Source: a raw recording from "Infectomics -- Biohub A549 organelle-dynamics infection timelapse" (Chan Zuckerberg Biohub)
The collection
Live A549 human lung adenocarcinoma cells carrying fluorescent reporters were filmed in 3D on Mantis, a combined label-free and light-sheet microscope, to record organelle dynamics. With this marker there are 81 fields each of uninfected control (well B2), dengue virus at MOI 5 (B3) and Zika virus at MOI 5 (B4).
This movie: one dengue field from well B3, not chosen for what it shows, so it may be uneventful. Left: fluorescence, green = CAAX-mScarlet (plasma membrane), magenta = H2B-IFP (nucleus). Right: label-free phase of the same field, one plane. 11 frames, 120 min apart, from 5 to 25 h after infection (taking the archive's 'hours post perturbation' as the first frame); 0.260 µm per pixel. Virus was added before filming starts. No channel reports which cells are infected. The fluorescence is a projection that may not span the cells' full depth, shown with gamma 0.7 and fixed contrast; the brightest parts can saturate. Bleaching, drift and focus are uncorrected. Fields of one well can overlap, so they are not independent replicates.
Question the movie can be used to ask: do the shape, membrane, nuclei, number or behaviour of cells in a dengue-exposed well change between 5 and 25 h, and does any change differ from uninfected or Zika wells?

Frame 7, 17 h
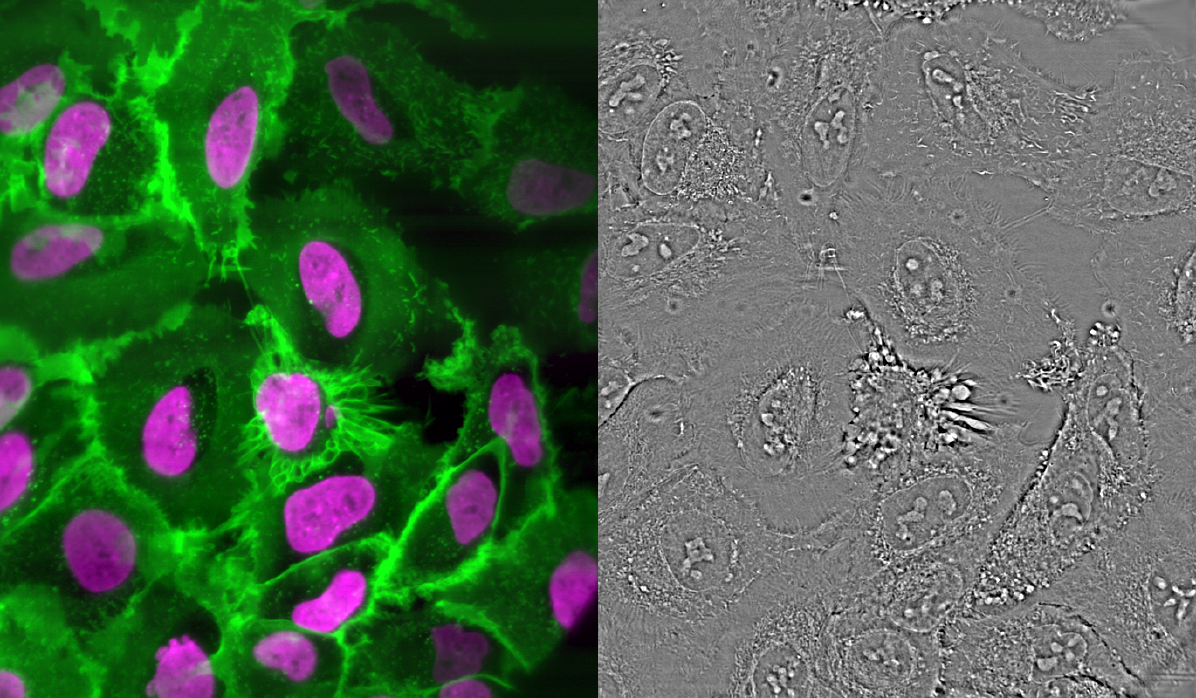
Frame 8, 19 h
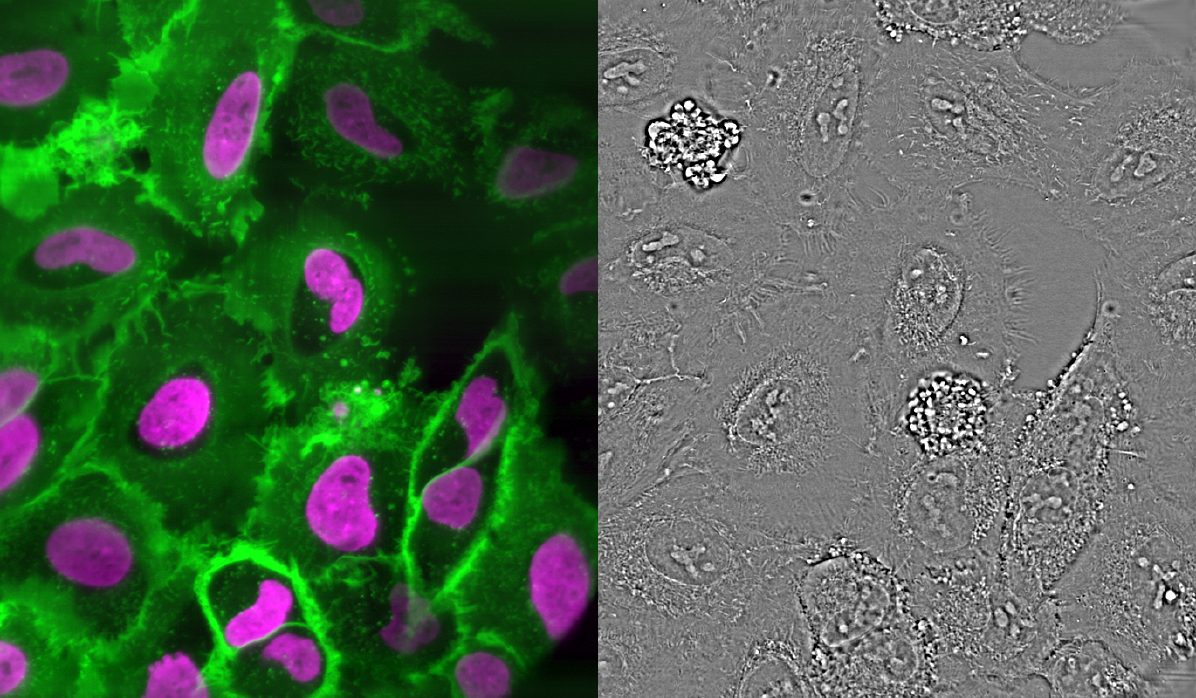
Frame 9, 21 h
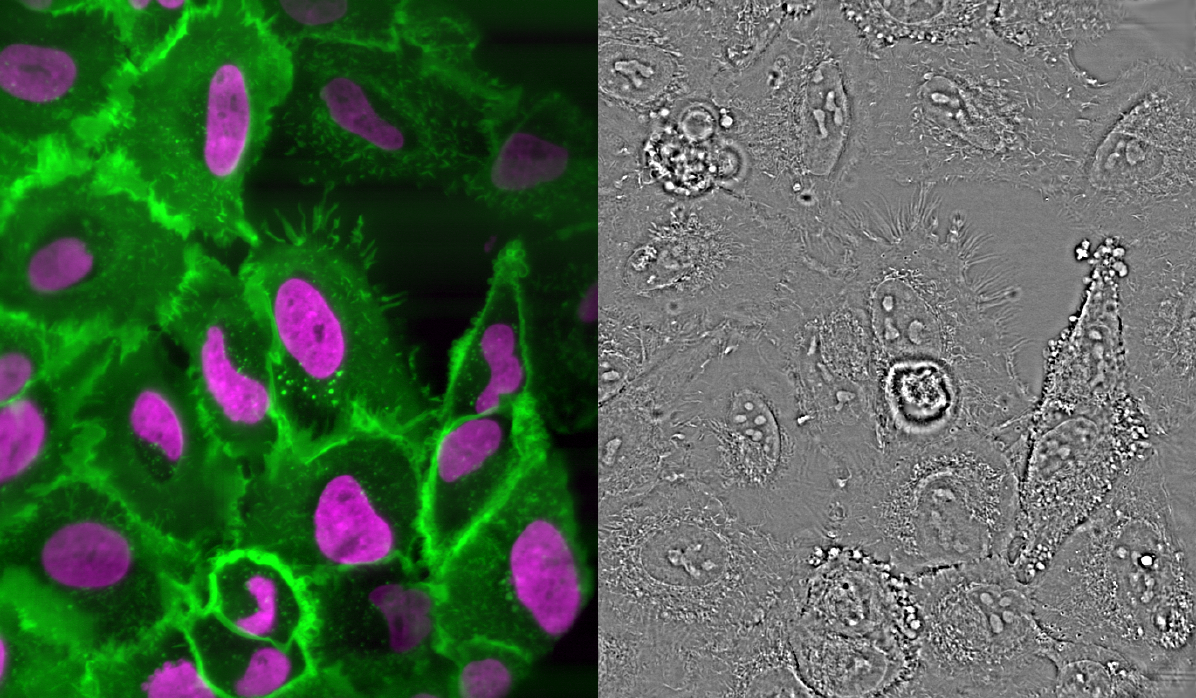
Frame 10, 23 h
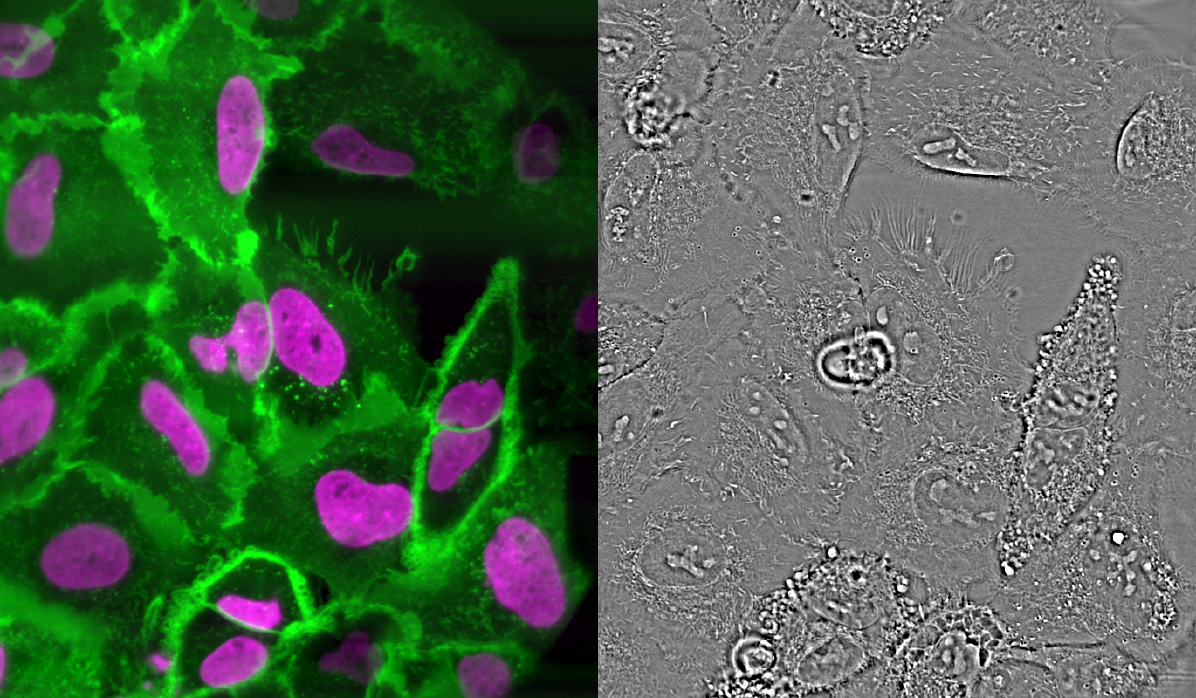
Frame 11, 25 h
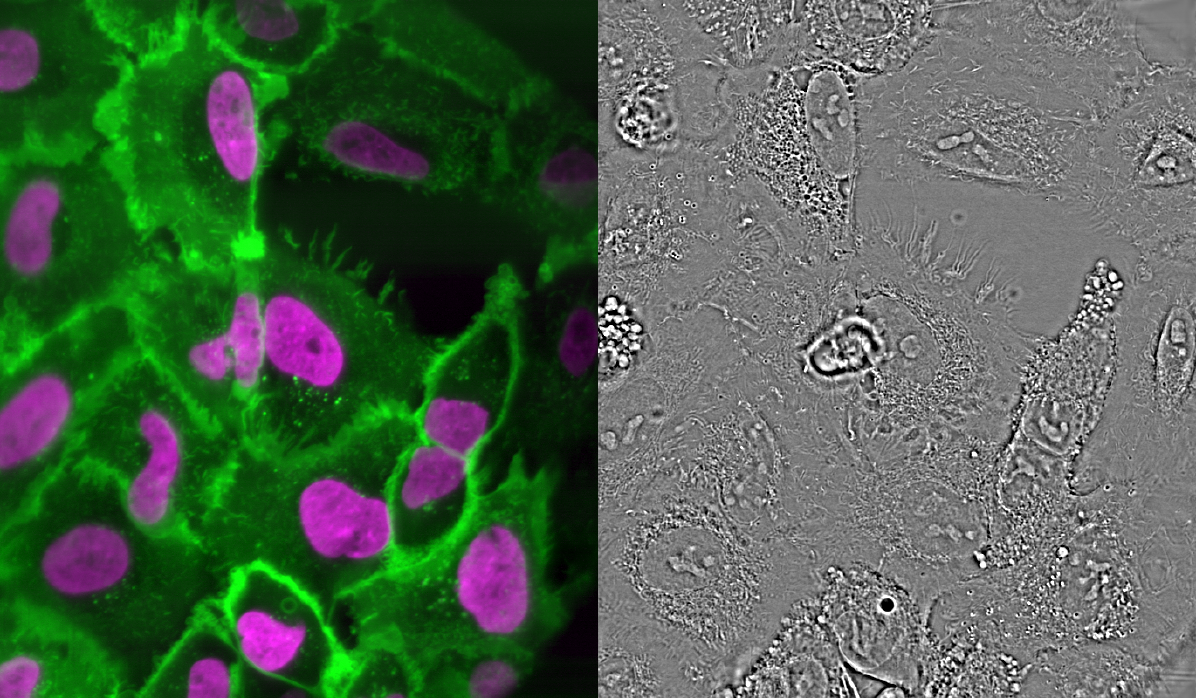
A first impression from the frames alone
Phase-dark, CAAX-negative vacuoles fill the perinuclear cytoplasm while one cell stays spread. Seen: within one 2 h interval the upper cell fills with closely packed vacuoles that are darker than cytoplasm in phase and not outlined by CAAX. Its nucleus stays smooth and its footprint stays spread. Known: Zika makes ER-derived vacuoles before paraptosis-like death. Inference: swollen ER or endolysosomes in a dengue well, perhaps an early non-apoptotic state distinct from the bleb-cluster deaths. The earlier notes found similar cells in another dengue field and a Zika field but not in three uninfected fields.

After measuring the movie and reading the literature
Foamy cells appear late in virus-exposed wells
Around a day after dengue or Zika virus was added, 4 of about 43 lung cells in three fields were packed with clear bubbles while still attached, against 0 of 57 in three uninfected fields, but whether those cells were infected was not tested.

What cannot be tested here comes first: no channel shows infection, no label shows the organelle, filming stops at 25 h, and there is one well per condition. Cause, mechanism and fate are therefore inference.

What is seen: in this dengue well one flat A549 cell changed abruptly at the end of filming. At 21 and 23 h its cytoplasm held a fine thread-like network; at 25 h the space beside the nucleus was packed with round phase-dark bodies. Strong dark peaks in a fixed region rose from 7 to 132, and bodies had a median diameter of 0.93 µm. The nucleus kept its smooth outline and the cell stayed spread. Texture elsewhere barely changed, so a focus shift is unlikely. The phase is a single plane, so projection or averaging cannot have created the bodies. The fluorescence is a projection and could hide thin rims.

Only 1 of the 2 named cells holds up. The dome cell has a single vacuole with a CAAX ring, and single dark vacuoles also occur in uninfected fields. Its neighbour fills with larger vacuoles at 23 h.

At 25 h clear vacuole-filled cells were 4 of about 43 nuclei in three virus-exposed fields (dengue 2 of 30, Zika 2 of about 13) and 0 of 57 in three uninfected fields (scoring partly blind). By eye none appeared in uninfected fields at 19-23 h, nor clearly in infected fields at 9, 15 or 19 h. The two dengue fields share a well and may overlap.

Evidence against: automatic dark-spot counts rise in all wells or respond to blebbing cells, and overlap between conditions at earlier times. The claim of CAAX-negative membranes is weaker than first stated: the upper cell shows no rim (0.35 ± 0.34), but three other vacuolated cells give small positive values near 2 SEM, and the test scores only 5 on an evident ring. Endolysosomal swelling stays open, and mitochondrial change may contribute.

The best reading is a late flavivirus-associated vacuolation, probably of the ER. The nearest paper opened shows caspase-independent vacuolation in Zika-infected myoblasts, and reviews describe ER-derived vacuoles with Zika. The primary Zika paper could not be opened. For dengue the closest is vacuolated monocytes in blood cultures. There is no source paper. What may be new is a similar appearance in live A549 cells of a dengue well; that dengue causes it is not shown. Viral antigen, ER and LAMP1 labels, replicate wells and longer filming would decide.

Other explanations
1. Endolysosomal or macropinocytic swelling, about 25%. For: round, phase-dark, rapid; small positive CAAX rim values of about 2 SEM in three of the four vacuolated cells measured; the dome vacuole is CAAX-ringed. Against: no obvious rims by eye, even on vacuoles of 2-4 µm. Late endosomes may carry little CAAX, so this stays open.
2. Mitochondrial swelling or fragmentation as main source, about 15%. For: the thread-like network at 21-23 h gives way to beads at 25 h. Against: honeycomb vacuoles up to 4 µm elsewhere.
3. Well difference, stress or light damage unrelated to virus, about 20%. For: one well per condition, few cells, infected fields look sparser with more debris, and uninfected cells also have isolated large vacuoles or a small cluster. Against: 0 of 57 uninfected nuclei under the same imaging.
4. Focus or reconstruction effect, <5%. Neighbours unchanged, nucleus and nucleoli sharp.
5. Lipid droplets, <3%: expected phase-bright here; these are dark (inference).

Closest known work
Nearest opened: PMC7508361 (passages). Zika-infected human myoblasts show caspase-independent, paraptosis-like vacuolation, by EM at 48 h with a less dense ER lumen. Same: flavivirus, vacuole-filled cytoplasm. Differs: Zika, primary muscle, organelle identified.
PMC6971992 (opened at passages): review reporting time-lapse and EM of ER-derived vacuoles in Zika-infected cells, PI3K/Akt-dependent and not blocked by ZVAD. Zika only in the passages read.
PMC8121593 (opened at passages): dengue vacuolates monocytes in whole blood, 82.5% vs 24.1% mock at 24 h, linked to TNF-alpha. Same virus; differs in cell, stain and no productive replication.
PMC11546839 (opened at passages): paraptosis review; says data on virus-induced paraptosis are limited, names Zika and also epithelial cells, not dengue in the passages returned.
PMC7290589 (opened at passages): Zika in A549; no vacuole passage beyond a citation.
Monel et al. 2017 EMBO J, PMC5470047: could not be opened, known only through citing papers; the primary Zika vacuolation report.
Abstracts only: PMC9555206 and PMC7697661 (Zika vacuoles in neural progenitors); PMC9267113 (drug-induced methuosis in A549); PMC11166935 (label-free SARS-CoV-2 imaging).
Left as possibly new: the same appearance in live A549 cells of a dengue well, with onset within 2 h.

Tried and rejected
Measurements that went against the reading or did not help:
- Weak dark spots per field rise with time in every well, uninfected included (for example 1807 to 3625), and do not separate conditions.
- Filled round dark spots: window maxima at 23-25 h were 13-17 (main), 15-16 (dengue 2), 11-17 (Zika) and 8-10 (uninfected), but uninfected windows reach 13 at earlier times, overlapping.
- Multi-scale detector: 25 h maxima 60, 63, 73 (infected) against 31, 38, 24 (uninfected), but it also fires on blebbing or rounded bodies and reads 65 in the main movie at 19 h and 61 in Zika at 19 h, before vacuoles. Not a vacuole count.
- CAAX rim test: small positive values in three of four vacuolated cells; only +5 on the known ring, so weak.
- Dome cell as an example: rejected.
- Fate: not testable.

